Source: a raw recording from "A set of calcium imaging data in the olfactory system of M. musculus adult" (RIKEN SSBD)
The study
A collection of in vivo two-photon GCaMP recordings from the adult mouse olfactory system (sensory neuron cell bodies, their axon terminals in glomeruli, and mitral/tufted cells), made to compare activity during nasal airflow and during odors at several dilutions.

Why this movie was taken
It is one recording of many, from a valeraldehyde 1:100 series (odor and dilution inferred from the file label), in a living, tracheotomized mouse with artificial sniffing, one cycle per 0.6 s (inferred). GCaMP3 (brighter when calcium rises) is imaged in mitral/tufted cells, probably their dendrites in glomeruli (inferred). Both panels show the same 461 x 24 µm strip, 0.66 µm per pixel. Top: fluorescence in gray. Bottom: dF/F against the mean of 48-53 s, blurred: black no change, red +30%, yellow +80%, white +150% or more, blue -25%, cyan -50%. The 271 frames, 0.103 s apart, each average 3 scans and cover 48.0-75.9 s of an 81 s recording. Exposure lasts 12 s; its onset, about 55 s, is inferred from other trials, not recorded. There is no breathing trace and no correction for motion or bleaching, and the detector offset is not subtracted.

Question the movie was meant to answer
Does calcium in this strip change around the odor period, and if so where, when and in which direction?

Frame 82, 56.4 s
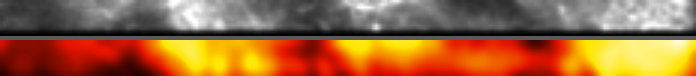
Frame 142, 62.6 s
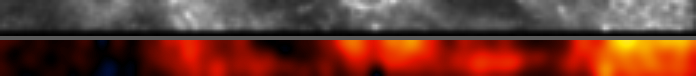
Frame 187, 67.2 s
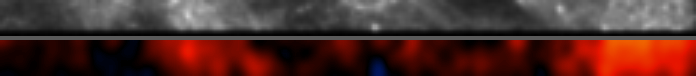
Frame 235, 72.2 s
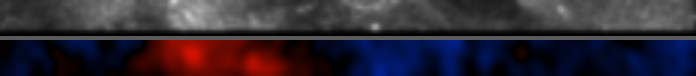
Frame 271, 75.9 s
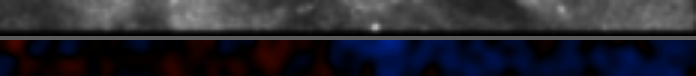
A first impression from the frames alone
One glomerular group is re-excited when its neighbours lose odor drive. Seen: as the far-end and middle groups collapse (67.2-67.8 s), the near-side tufts climb to about +35-40%, roughly level with or above their last odor pulses. They stay high until about 70.3 s and fade by about 74.5 s. A GCaMP3 tail can only fall, so calcium must have been driven up again. Inference: either the tufts are released from lateral or presynaptic inhibition imposed by the silenced groups, or a sensitive receptor is driven harder as concentration falls through its preferred range. The same tufts also responded during odor, so they are an ON-plus-OFF unit and not a pure OFF unit. The silence of both neighbours at that moment makes this the most informative event in the movie.

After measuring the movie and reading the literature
One bulb region re-brightens when odor stops
In four of four recordings of one spot in one mouse olfactory bulb, a group of dendrites brightens again for several seconds when the odor ends and its neighbours fall silent, and in two of the four its sniff-linked pulses clearly shift to later in the sniff cycle.

What the claim lacks comes first: no blank, weaker dose, sensory-terminal or drug recording was available, so the cause is untested, and all four recordings are of one site.

Seen: valeraldehyde drives three groups of mitral/tufted dendrites. At about 67 s the middle and far-end groups stop and fall slightly below baseline. The group between the quiet end and the middle does the opposite in 4 of 4 trials. In the main movie its one-sniff average climbs from 0.25 to 0.44 in about 1.2 s and takes over five seconds to fade. It is not an indicator tail, since the far-end group decays in about 0.3 s. The main movie is stable, equally sharp before and after offset, and barely clipped. Three-scan averaging and display scaling cannot confine such a rise to one group. The first reader was right about place, time and direction, and about calcium being driven up again.

The after-response still pulses with the artificial sniff in all four trials, so airflow still gates it. Its pulses come later in the cycle than during odor. I first took this as a jump in all four trials; a check narrowed it. From late odor to after odor the shift is 79, 70, 141 and 130 degrees, but the middle group also moves later by 42, 22, 34 and 43, and sham comparisons inside the odor reach 62 and 40 degrees in trials 12 and 13. The shift is clear in 2 of 4 trials (14 and 15). Subtracting neighbour light at full weight shrinks it to 55-77 degrees without abolishing it. In trials 12 and 13 this group already had a weak late rhythm before odor, so late timing there could be a return to its no-odor state.

Mechanism, inferred: lingering odor acting on a group that neighbours had inhibited (about 45%). Recovery of the sensory neurons is the main rival (25%), then intrinsic or cortical after-activity (18%) and a delivery artefact (10%). Against lateral inhibition, brief far-end pulses in trials 12 and 13 come with a rise in this group. Both of the first reader's mechanisms stay open.

The nearest paper opened, PMC13066794, already reports OFF responses in mouse mitral/tufted glomeruli lasting seconds and suggests release of inhibition. Decrement-selective cells (PMC6397952) and dose-reversed excitation (PMC5890244) are also known. What is left as new is OFF activity in the same neuropil that responds during odor, with a later sniff phase in two of four trials. The probable source paper could not be opened and may plot these traces. The decisive test is sensory-terminal imaging of this glomerulus with odor and flow monitored, plus a blank.

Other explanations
1. Sensory-neuron level (about 25%): high dose blocks or desensitizes these neurons and they recover as odor washes out, or odor leaves mucus between clean inhalations. For: sniff-locking and slow decay; clean-air suppression of some inputs is reported (PMC6597857). Against: nothing decisive; terminals were not imaged. This includes the first reader's concentration-optimum idea.
2. Intrinsic or cortical-feedback after-response (about 18%). For: OFF responses lasting seconds are known (PMC13066794). Against: sniff-locking needs a rhythmic drive as well, though A has weak rhythm before odor, so this is not excluded.
3. Delivery artefact, e.g. a puff or contaminant at valve closure (about 10%). For: no odor or flow trace and no blank. Against: M and F do not respond; several seconds long.
4. Motion, focus, bleaching, display or averaging (about 2% for the re-excitation). Against: main movie stable and equally sharp; 1 px of shift changes A by only 0.2% there.
5. Light scattered from neighbours: cannot make the OFF rise, since they are silent. It CAN inflate the phase shift: subtracting the gap or quiet strip leaves it almost unchanged (main movie 87-92 to 205-210 deg), but subtracting M at full weight shrinks it from about 121 to 74 deg in the main movie (139 to 213) and to 55-77 deg across trials. My earlier vector argument that this could be dismissed was too strong.

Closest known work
Nearest: PMC13066794 (opened). Mouse mitral/tufted glomeruli give OFF responses for seconds after odor, anticorrelated with ON; release of odor-evoked inhibition is suggested. Same: OFF in some glomeruli while others fall. Left as new: OFF in the same neuropil that also responds during odor, and a later sniff phase (clear in 2 of 4 trials); the passages read give no sniff phase.
PMC6397952 (opened): M/T cells selective for concentration decrements. Differs: single units, twofold steps.
PMC3578271 (opened): OFF calcium responses in juxtaglomerular neurons. Differs: cell class.
PMC5890244 (opened): raising dose of a weak ligand can attenuate or reverse excitation. Differs: first sniff only.
PMC4672005 (opened): lower dose delays responses. Differs: far smaller shifts, no offset.
PMC6597857 (opened): artificial inhalation, diverse latencies, clean-air suppression. Differs: no post-odor phase in passages read.
PMC3610170 (opened): apparent offset responses from sniff bursts. Differs: sniff rate here is unchanged.
PMC7335155, PMC8127944 (opened): no offset phase result in passages read.

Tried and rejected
Indicator tail: rejected; A rises while F decays with tau about 0.3 s.
Motion, focus, clipping, repeated frames: rejected for the main movie and trial 14. Trial 12 is compromised in size (shift, sharpness, clipping), not in direction.
Sniff-rate change: rejected; odor rate about 1.67 Hz, A afterwards 1.63-1.66 Hz.
Sniff-locked motion: at most 0.19 px, and <=0.7% dF/F per px, far below A's rhythm.
Averaging and display: each frame averages 3 scans (0.103 s, about 6 frames per sniff); this cannot move phase in one region relative to another or create a several-second rise. The offset not being subtracted scales dF/F down, clipping can lower peaks; neither makes a rise. The excerpt ends at 75.9 s, so late recovery is cut.
Phase jump in 4 of 4: withdrawn; narrowed to 2 of 4 after sham and M comparisons.
A direction of 'later': a shift of 130 deg later equals 230 deg earlier, so it rests on the smaller step and on the gradual drift seen across offset.
Separate ON and OFF dendrites: not resolved; maps within A correlate 0.80-0.95.
Larger OFF with smaller ON across trials: not used; four trials in order with a changed field.

